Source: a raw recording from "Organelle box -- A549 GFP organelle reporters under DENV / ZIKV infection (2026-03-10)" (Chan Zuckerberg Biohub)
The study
Live A549 human lung adenocarcinoma cells, each well carrying one GFP-tagged organelle marker, were imaged on a spinning-disk confocal every 6 h in two uninfected wells, a Dengue-virus well and a Zika-virus well. The collection allows organelle markers and cell appearance to be compared across these conditions.

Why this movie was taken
It is one field of an uninfected control well (B4); no virus was added. Left panel: GFP-tagged SLC3A2, a plasma membrane marker, as a maximum projection that may not span the whole cell depth, shown with gamma 0.7; the brightest parts can saturate. Right panel: label-free phase of the same field, one plane, reconstructed from brightfield. There are only 4 frames, at 0, 6, 12 and 18 h after the first frame; filming began a few hours after virus was added to the infected wells. Scale is 0.353 µm per pixel, each panel about 210 µm wide. Cells can move, divide or detach unseen between frames. No correction for bleaching, drift or focus was added. The field was not chosen for what it shows and may be uneventful.

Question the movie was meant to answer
Without virus, what do the number, shape and arrangement of the cells and their SLC3A2-GFP signal do over 18 h, if anything, as a baseline for the infected wells?

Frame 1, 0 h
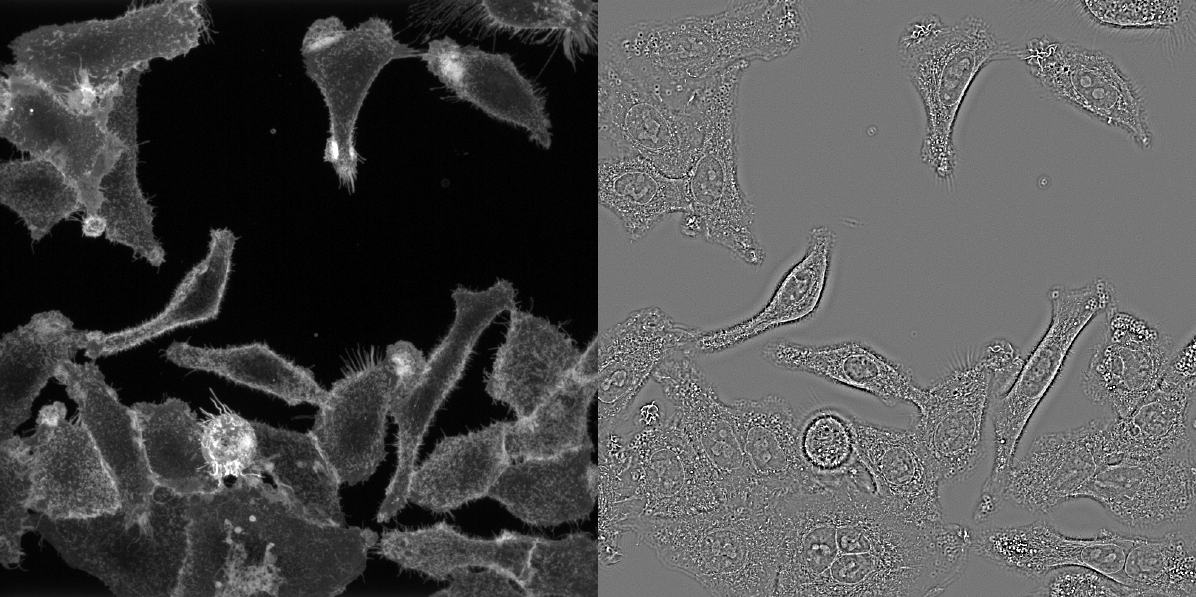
These A549 cells, an epithelial line from a human lung adenocarcinoma, are growing as a subconfluent culture without virus. SLC3A2 (CD98 heavy chain) is a single-pass membrane glycoprotein. In other work it brings amino-acid transporters such as LAT1 to the cell surface and supports β-integrin signalling, so its GFP tag reports both the plasma membrane and a protein tied to nutrient uptake and adhesion. The movie tests what growth, migration and division alone do to this pattern over 18 h.

The marker is mostly at the surface now: it lines cell edges and contacts, fills fine protrusions and speckles the cell faces, probably as microvilli or small membrane folds. Cells pack into patches around a large open area, while those at its margin are stretched into spindles, with narrow ends and spiky fringes that suggest motility; one frame cannot give direction or separate filopodia from retraction fibres. In the lower patch, one cell has rounded up, with intense SLC3A2 signal and radiating fibres, as expected when a cell entering mitosis draws in its footprint and stacks membrane in projection. No chromosomes are resolved, so detachment or early death remains possible. Below it, a broad, thin cell appears to hold several clustered nuclei, perhaps from failed cytokinesis or fusion.

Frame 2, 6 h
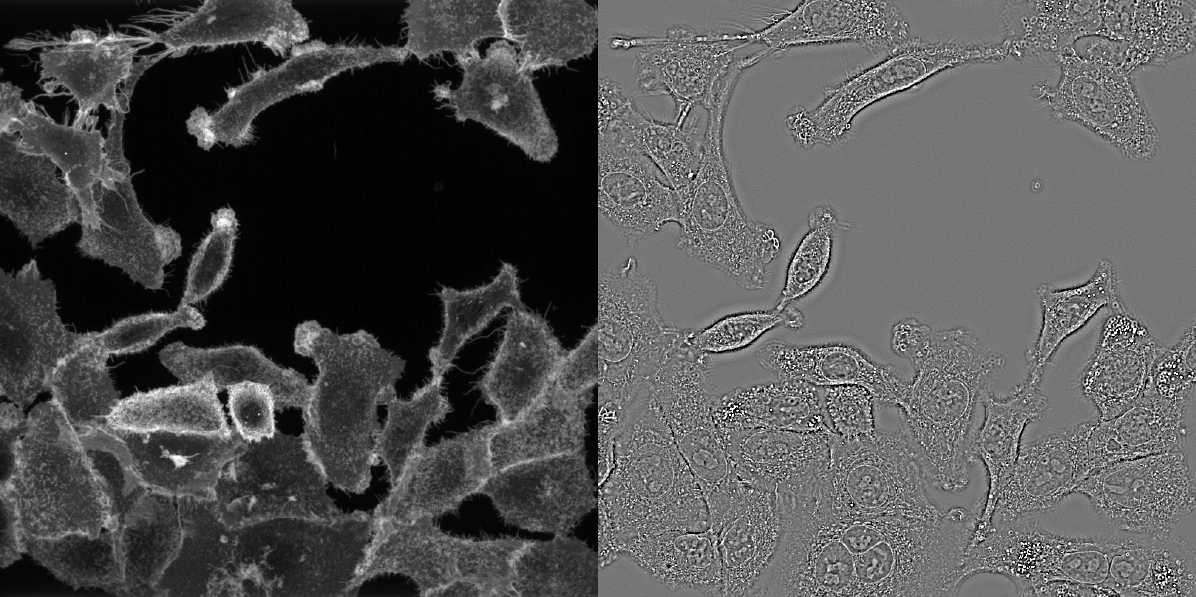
The culture is growing and rearranging: some cells appear to have divided, while cells at the margin keep exploring the open area. The spindle cell beside the lower patch has been replaced by two shorter spindles joined tip to tip, and the long cell on the patch's other side by a similar tethered pair. Both fit mitosis followed by re-spreading, although neither division was caught. Near the rounded cell's former position lie two cells with strong SLC3A2 signal, plausibly its daughters. This favours mitosis over death, but their unequal footprints and the long gap leave lineage uncertain.

Compact, SLC3A2-rich knobs, already present on several margin cells at 0 h, persist or reappear at cell ends, probably as ruffles where folding stacks membrane rather than local enrichment of the protein. The upper wedge-shaped cell has become a long spindle that still carries such a knob facing the gap. At the upper left, a straight process about 50 µm long and thinner fibres stretch between cells, probably a drawn-out tail with retraction fibres left as they moved apart. The multinucleate cell persists, its three nuclei still clustered.

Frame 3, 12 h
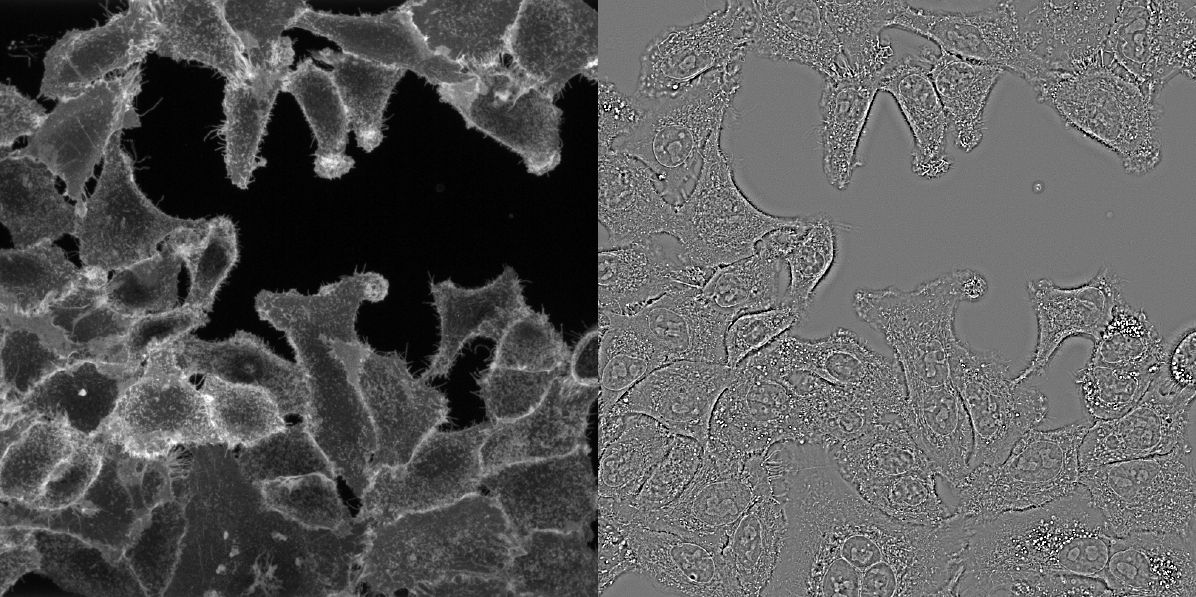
The culture is becoming more crowded and closing in on the open area, with cells now covering about three-quarters of the field against 63% at 6 h, through what looks like a mix of proliferation and migration. The left and lower patches now meet: the two tethered spindles beside them have lost most of their isolation and lie against neighbours, with SLC3A2 marking the new contacts. Along the upper margin, three short tapered cells point into the gap where the long spindle was. It may have divided or moved, and others may have arrived; their ends, two with ruffled knobs, may be protruding or merely anchored.

One division may have stopped short. The broad margin cell of the lower patch, which had a single large nucleus at 6 h, now holds two within one outline, with no SLC3A2-lined contact between them. Nuclear division without completed cytokinesis is the simplest reading, though fusion or a boundary hidden in projection is possible.

The two strongly labelled cells are broader and closer in size, supporting their reading as daughters. Their signal is still about 1.6 times the field average after spreading, so rounding alone does not explain it; their lineage probably carries more SLC3A2-GFP, or they remain thicker. Small paired cells at the right margin and lower left suggest further divisions, and a newly rounded cell at the right edge may be entering mitosis. The trinucleate cell persists, spread thin.

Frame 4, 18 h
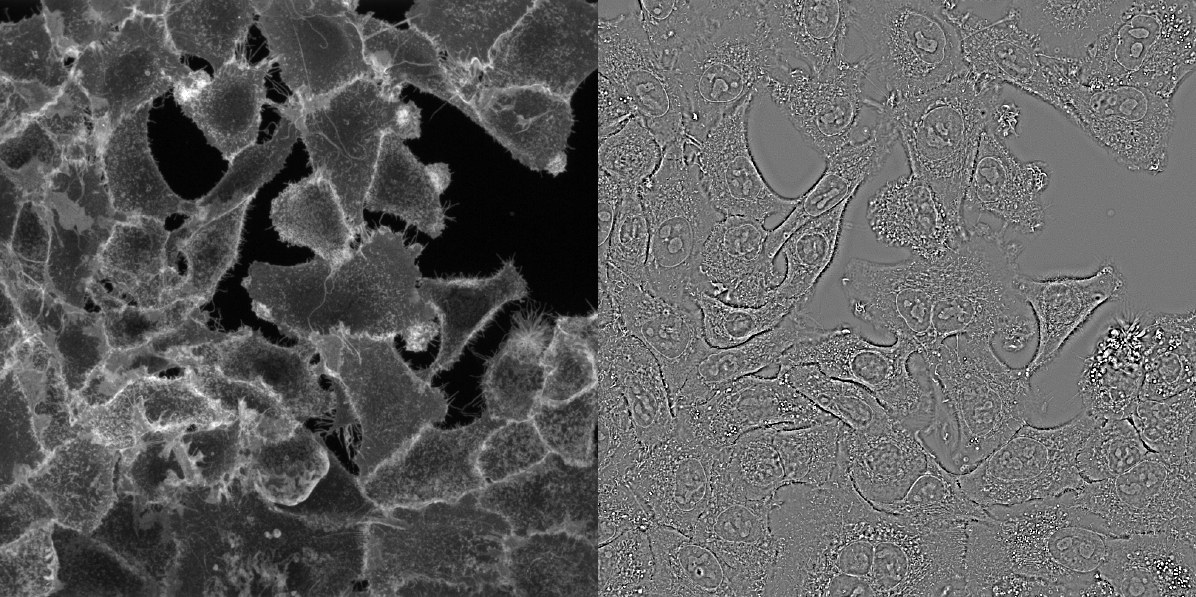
The culture has bridged the middle of the open area, probably through migration and spreading in this interval: cells now cover nearly 90% of the field, a larger rise than in the number of nuclei. Cells from the upper margin and the broad binucleate cell from the lower patch now meet, leaving separate gaps, with SLC3A2 outlining the new contacts. The binucleate cell's nuclei lie about 25 µm further into the gap, fibres line the bare strip behind it, and its smooth, faintly labelled front fits a thin lamella. It still shows no boundary between its nuclei, which favours a lasting binucleate state. Its bright, ruffled knobs lie on the side away from this contact, whereas several upper cells' knobs face the remaining opening, so a knob does not by itself mark the leading end; some may be retracting or weakly attached.

Long SLC3A2-positive fibres cross several cell faces, probably retraction fibres or tethers left as cells slid past one another. Two cells at the bright pair's position are still labelled at roughly 1.4 to 1.7 times the field average, despite overlapping neighbours, which keeps the high-expression lineage idea alive. The right-edge round cell is no longer evident; a spread, granule-bearing cell at that edge may be it or a daughter. Beside it, a granular cell carries a dense tuft of spikes, perhaps partly retracted; the tuft is new, but cells here have held such granules since 0 h. The trinucleate cell persists. Without virus, then, the baseline is crowding, reshaping and gap closure, with SLC3A2 remaining mainly at the surface.

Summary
A549 cells grow as a motile, loosely cohesive epithelium: they adhere, protrude into free space, divide and form contacts when they meet. SLC3A2-GFP marks their surface, including edges, contacts and fine projections; in other work the protein supports amino-acid transport (PMC10562705) and integrin signalling (PMC3879186).

At 0 h, patches of cells surrounded a large open area, and one cell had rounded up, probably for mitosis. By 6 h, two tethered spindle pairs stood where single spindles had been, and two strongly labelled cells lay near the rounded cell's former position. These fit three divisions, none caught. By 12 h, the left and lower patches had joined, tapered cells pointed into the gap from above, and a broad margin cell had gone from one nucleus to two without a visible boundary. By 18 h, this binucleate cell had met cells from above across the middle, leaving separate openings. Growth in cell number can account for most of the added cover, while migration and spreading carried cells across the gap. A trinucleate cell persisted throughout.

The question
The movie answers this partly. Without virus, cell cover rises from about 56% to 63%, 76% and 89% of the field, and visible nuclei from roughly 28 to 48 by hand count, so cover per nucleus shows no clear increase. Isolated spindles give way to broader, contacting cells. SLC3A2 stays mainly at the surface and outlines new contacts at 12 and 18 h, with no evident shift into the cell interior. Irregular bright patches lie within some cell outlines from the start, and projection cannot separate surface folds from internal pools. Mean signal over the covered area rises by less than a fifth, which crowding or overlap could produce; it was flat in a field from the other control well. Bright cells can reflect rounding, ruffles, overlap or cell-to-cell differences in label, since one bright pair stayed bright for 12 h; they are not by themselves signs of infection. Nor are rounding, multinucleation or the granular, spiky cell at 18 h. Six-hour gaps, cells crossing the field edges and a single field prevent rates of division, death or migration from being measured.

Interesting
1. Multinucleation: the broad lower cell holds three clustered nuclei from the start, and a margin cell with one nucleus at 6 h has two at 12 and 18 h. For the second cell, failed cytokinesis is the likelier origin, but fusion is not excluded; for the first, the origin is unknown. I am fairly sure both are multinucleate. Frequent imaging with nuclear and membrane labels would separate the two origins, and DNA content would show ploidy.

2. Membrane trails: long SLC3A2-positive fibres at the upper left at 6 h are followed, in the same place, by beaded and branched fragments on bare substrate at 12 h. The cells may leave retraction fibres, perhaps with migrasomes, that carry this protein. I am fairly sure of shed membrane, but migrasomes are a guess. Minute-scale imaging with tetraspanin-4, which stabilises them in other cells (PMC9950420), would test it.

3. Ruffled knobs: compact SLC3A2-rich ends are present from 0 h; many face free space, but some face away from new contacts at 18 h. They could be protrusive ruffles, retracting ends or stores of folded membrane. I am sure they exist, and they occur in another control well, but I am unsure of their function. Actin imaging with a second membrane marker would distinguish folding from SLC3A2 enrichment; Rac or myosin inhibition would test the mechanism.

